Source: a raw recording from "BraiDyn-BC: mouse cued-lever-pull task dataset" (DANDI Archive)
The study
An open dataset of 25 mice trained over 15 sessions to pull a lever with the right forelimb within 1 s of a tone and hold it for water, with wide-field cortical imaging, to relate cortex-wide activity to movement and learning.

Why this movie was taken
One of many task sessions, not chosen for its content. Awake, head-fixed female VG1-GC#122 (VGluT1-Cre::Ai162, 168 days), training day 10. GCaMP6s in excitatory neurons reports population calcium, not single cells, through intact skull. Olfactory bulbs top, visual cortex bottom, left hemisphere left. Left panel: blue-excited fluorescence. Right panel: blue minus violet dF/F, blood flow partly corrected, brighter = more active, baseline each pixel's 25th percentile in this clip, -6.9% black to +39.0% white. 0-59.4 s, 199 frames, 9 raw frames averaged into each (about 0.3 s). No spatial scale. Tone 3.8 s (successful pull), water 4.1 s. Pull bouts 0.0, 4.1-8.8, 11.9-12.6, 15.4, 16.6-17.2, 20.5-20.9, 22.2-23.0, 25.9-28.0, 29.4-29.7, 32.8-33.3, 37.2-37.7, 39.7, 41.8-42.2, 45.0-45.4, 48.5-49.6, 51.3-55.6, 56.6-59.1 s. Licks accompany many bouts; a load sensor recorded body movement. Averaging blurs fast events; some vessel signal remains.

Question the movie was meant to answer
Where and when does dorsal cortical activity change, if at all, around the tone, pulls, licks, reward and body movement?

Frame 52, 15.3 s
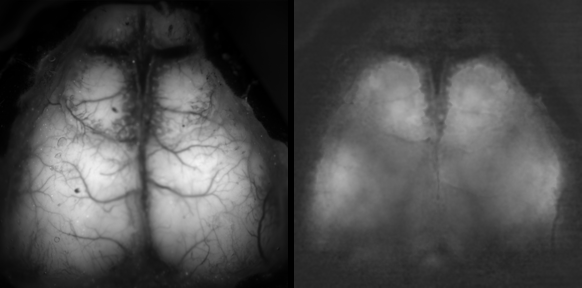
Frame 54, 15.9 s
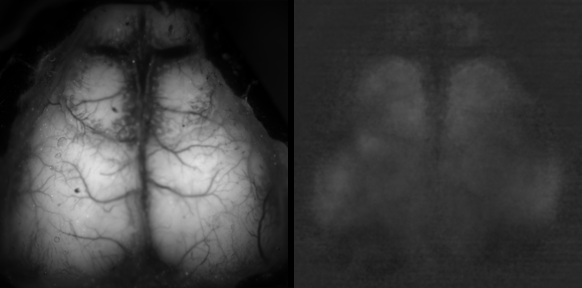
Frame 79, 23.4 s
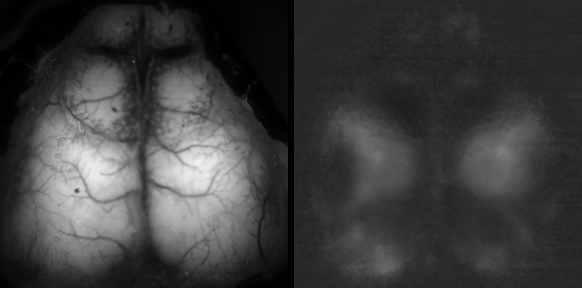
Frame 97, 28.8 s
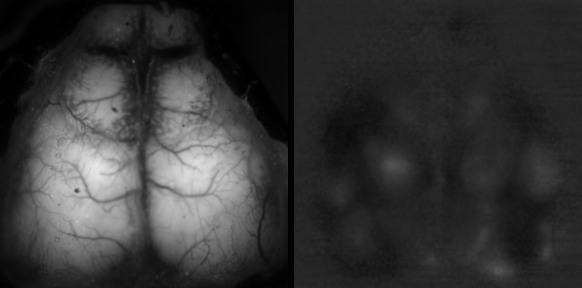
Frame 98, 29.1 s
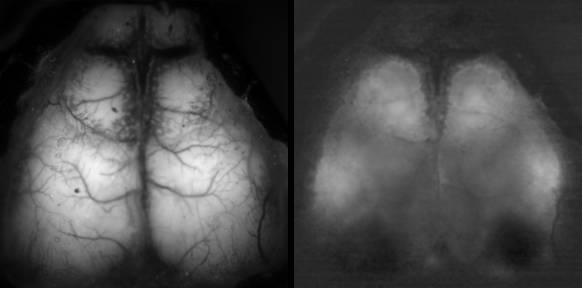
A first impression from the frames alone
Stereotyped, abrupt frontal-lateral event: behavioural state or interictal-like synchrony?. Seen: nearly the same map switches on within one averaged frame at 15.3 and 29.1 s, with matched frontal lobes and lateral patches, low posterior cortex and high amplitude, then collapses within about 0.6-0.9 s. The notes also report partial versions without a pull at 18.6 and 47.1 s, and close matches between pulls in other sessions of this mouse. Established: some transgenic lines with broad excitatory GCaMP6 expression show brief, large, stereotyped, epileptiform-like cortical events, often involving frontal and somatosensory areas. Inference: whisking, orofacial movement or arousal remains possible, but an interictal-like event has not been considered for this VGluT1-Cre::Ai162 mouse. Such events would contaminate movement and learning analyses. The weaker, slower versions at 44.4-45.0 and 56.1-56.4 s argue for a graded behavioural state.

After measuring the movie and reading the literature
Sudden two-sided cortex flashes in two mice
In clips from two of four mice, the front and sides of both cortical hemispheres light up together for well under a second; the flashes resemble abnormal spike-like events known from other calcium-sensor mice, but without electrical recordings or face video these clips cannot show whether they are abnormal.

The cause of these flashes could not be tested: no LFP, no unaveraged traces, no face video. What follows separates what is seen from what is inferred.

Seen: at 15.3 and 29.1 s the frontal cortex and a paired lateral patch light up in both hemispheres. Frontal signal climbs from about zero to 18-19% within one 0.3 s frame, lateral cortex follows in the same frame, visual cortex stays near baseline, and most of the signal is gone within 0.6-0.9 s. The two maps correlate at 0.92. The rise is in the blue channel alone, without image movement or saturation. Averaging hides the true width but could not have produced the event.

It repeats in 4 of 6 clips and 2 of 4 mice. Outside the main movie, 21 of 23 brief large frontal peaks in mice #122 and #117 share the map. Mice #124 and #53 have none that match, even when the threshold is scaled to their smaller signal range. One-minute excerpts say nothing about prevalence in the line.

A pull is not needed: of 13 events in #122, one starts inside a pull or lick bout and seven have no contact starting in the next 0.45 s. In #122 the events fall when body load is low (0.58 vs 1.05 by chance; 0.82 among frames outside bouts, p=0.014). This is not significant in #117 (p=0.17) or in the main session alone. A lever or lick contact follows 6 of 13 events, more than the 2.1 expected, but p=0.08 without the discovery session.

The nearest known result is Steinmetz and colleagues: large, brief, bilateral anterolateral flashes in some GCaMP6 lines, matched to LFP spikes and usually weak in visual cortex. The look is close. Against it, weaker versions of the map exist and amplitudes run through intermediate values, slow task events reach the same amplitude, and visual cortex produces bursts just as brief without the frontal lobes.

The source paper considered this possibility and says that no such activity was seen, citing a figure not available here. The first reader was wrong that it had not been considered. These clips do not refute the authors; they show that two of the four mice sampled have events that a prominence-width screen would flag.

I infer a spontaneous network burst, with or without a small facial movement, as most likely (65%), and interictal-like activity as possible (28%). Raw 30 Hz traces, face video from other sessions and LFP would decide.

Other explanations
1. Interictal-like event of the transgenic line (about 28%). The deciding test, LFP, cannot be run. For: 23 of 25 brief large frontal peaks in 2 of 4 mice share one bilateral map (2 of these 23 define it), >10% dF/F and usually little visual signal, like PMC5604087; none in #124 and #53 even with a range-scaled threshold. Against: graded amplitudes; equally brief visual bursts in #122, #117 and (smaller) #53; low-load bias in #122; the authors' statement that such events were absent. Widths cannot be compared at 0.3 s per frame.

2. Whisk, face twitch or micro-arousal (about 25%, counted within the best explanation). Needs face video. For: position suggests frontal plus whisker or face cortex; a lever or lick contact starts within 0.45 s of 6 of 13 onsets, against 2.1 expected from frames outside bouts (p=0.013). Against: p=0.08 in the two non-discovery sessions; 7 of 13 have none; low body load.

3. Pull or lick activity (<5%): 7 of 13 have no contact nearby; most pulls without an event show only a 0-15% frontal rise, with exceptions of 20-23%.

4. Illumination, motion, saturation or violet artefact (about 2%): checked and not supported in the main movie; not repeated in the other clips.

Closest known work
Nearest: PMC5604087 (Steinmetz 2017), opened, several sections. Same: large, brief, bilateral anterolateral flashes, usually weak or absent in visual cortex, found on prominence-width plots, in only some mice of a genotype. Differs: mainly Emx1-Cre;Ai93 and germline-recombined mice; Slc17a7-Cre;Camk2a-tTA;Ai93 1 of 5; Ai162 is not in its incidence table; LFP recorded there, not here. Left as new: look-alike events in 2 of 4 VGluT1-Cre::Ai162 mice, of unproven cause.

PMC12307678 (source), opened: same dataset; states that such events are absent.

PMC10089924, opened: low arousal goes with greater bi-hemispheric synchrony in mouse cortex; no such burst in the passages read.

PMC6476345, opened: alternating populations in synchronised states, rat auditory cortex; general kind only.

PMC11603655, opened: resting cortex-wide calcium events with virally expressed jGCaMP8m; no such event in the passages read.

PMC13326863 and PMC5196025, abstracts only: brief spontaneous whisking with subtle body twitches; whisker motor cortex in movement initiation. Leads only.

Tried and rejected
Motion, saturation and violet-subtraction artefact: not supported. Pull as cause: rejected. Brevity or abruptness as unique to this map: rejected. Absence in #124 and #53 as a threshold effect: tested with range-scaled thresholds, still 0 matching. Clean amplitude gap: not found; intermediate values on day 4 and in #117. Low load as general: fails in #117 (p=0.17) and in the main session alone. Contact after event: p=0.013-0.014 pooled but p=0.08 without the discovery session. Not run: LFP, 30 Hz blue and violet traces, face video, other mice and sessions. Searches found no direct match for Ai162 aberrant activity or for frontal bursts in quiet wakefulness.

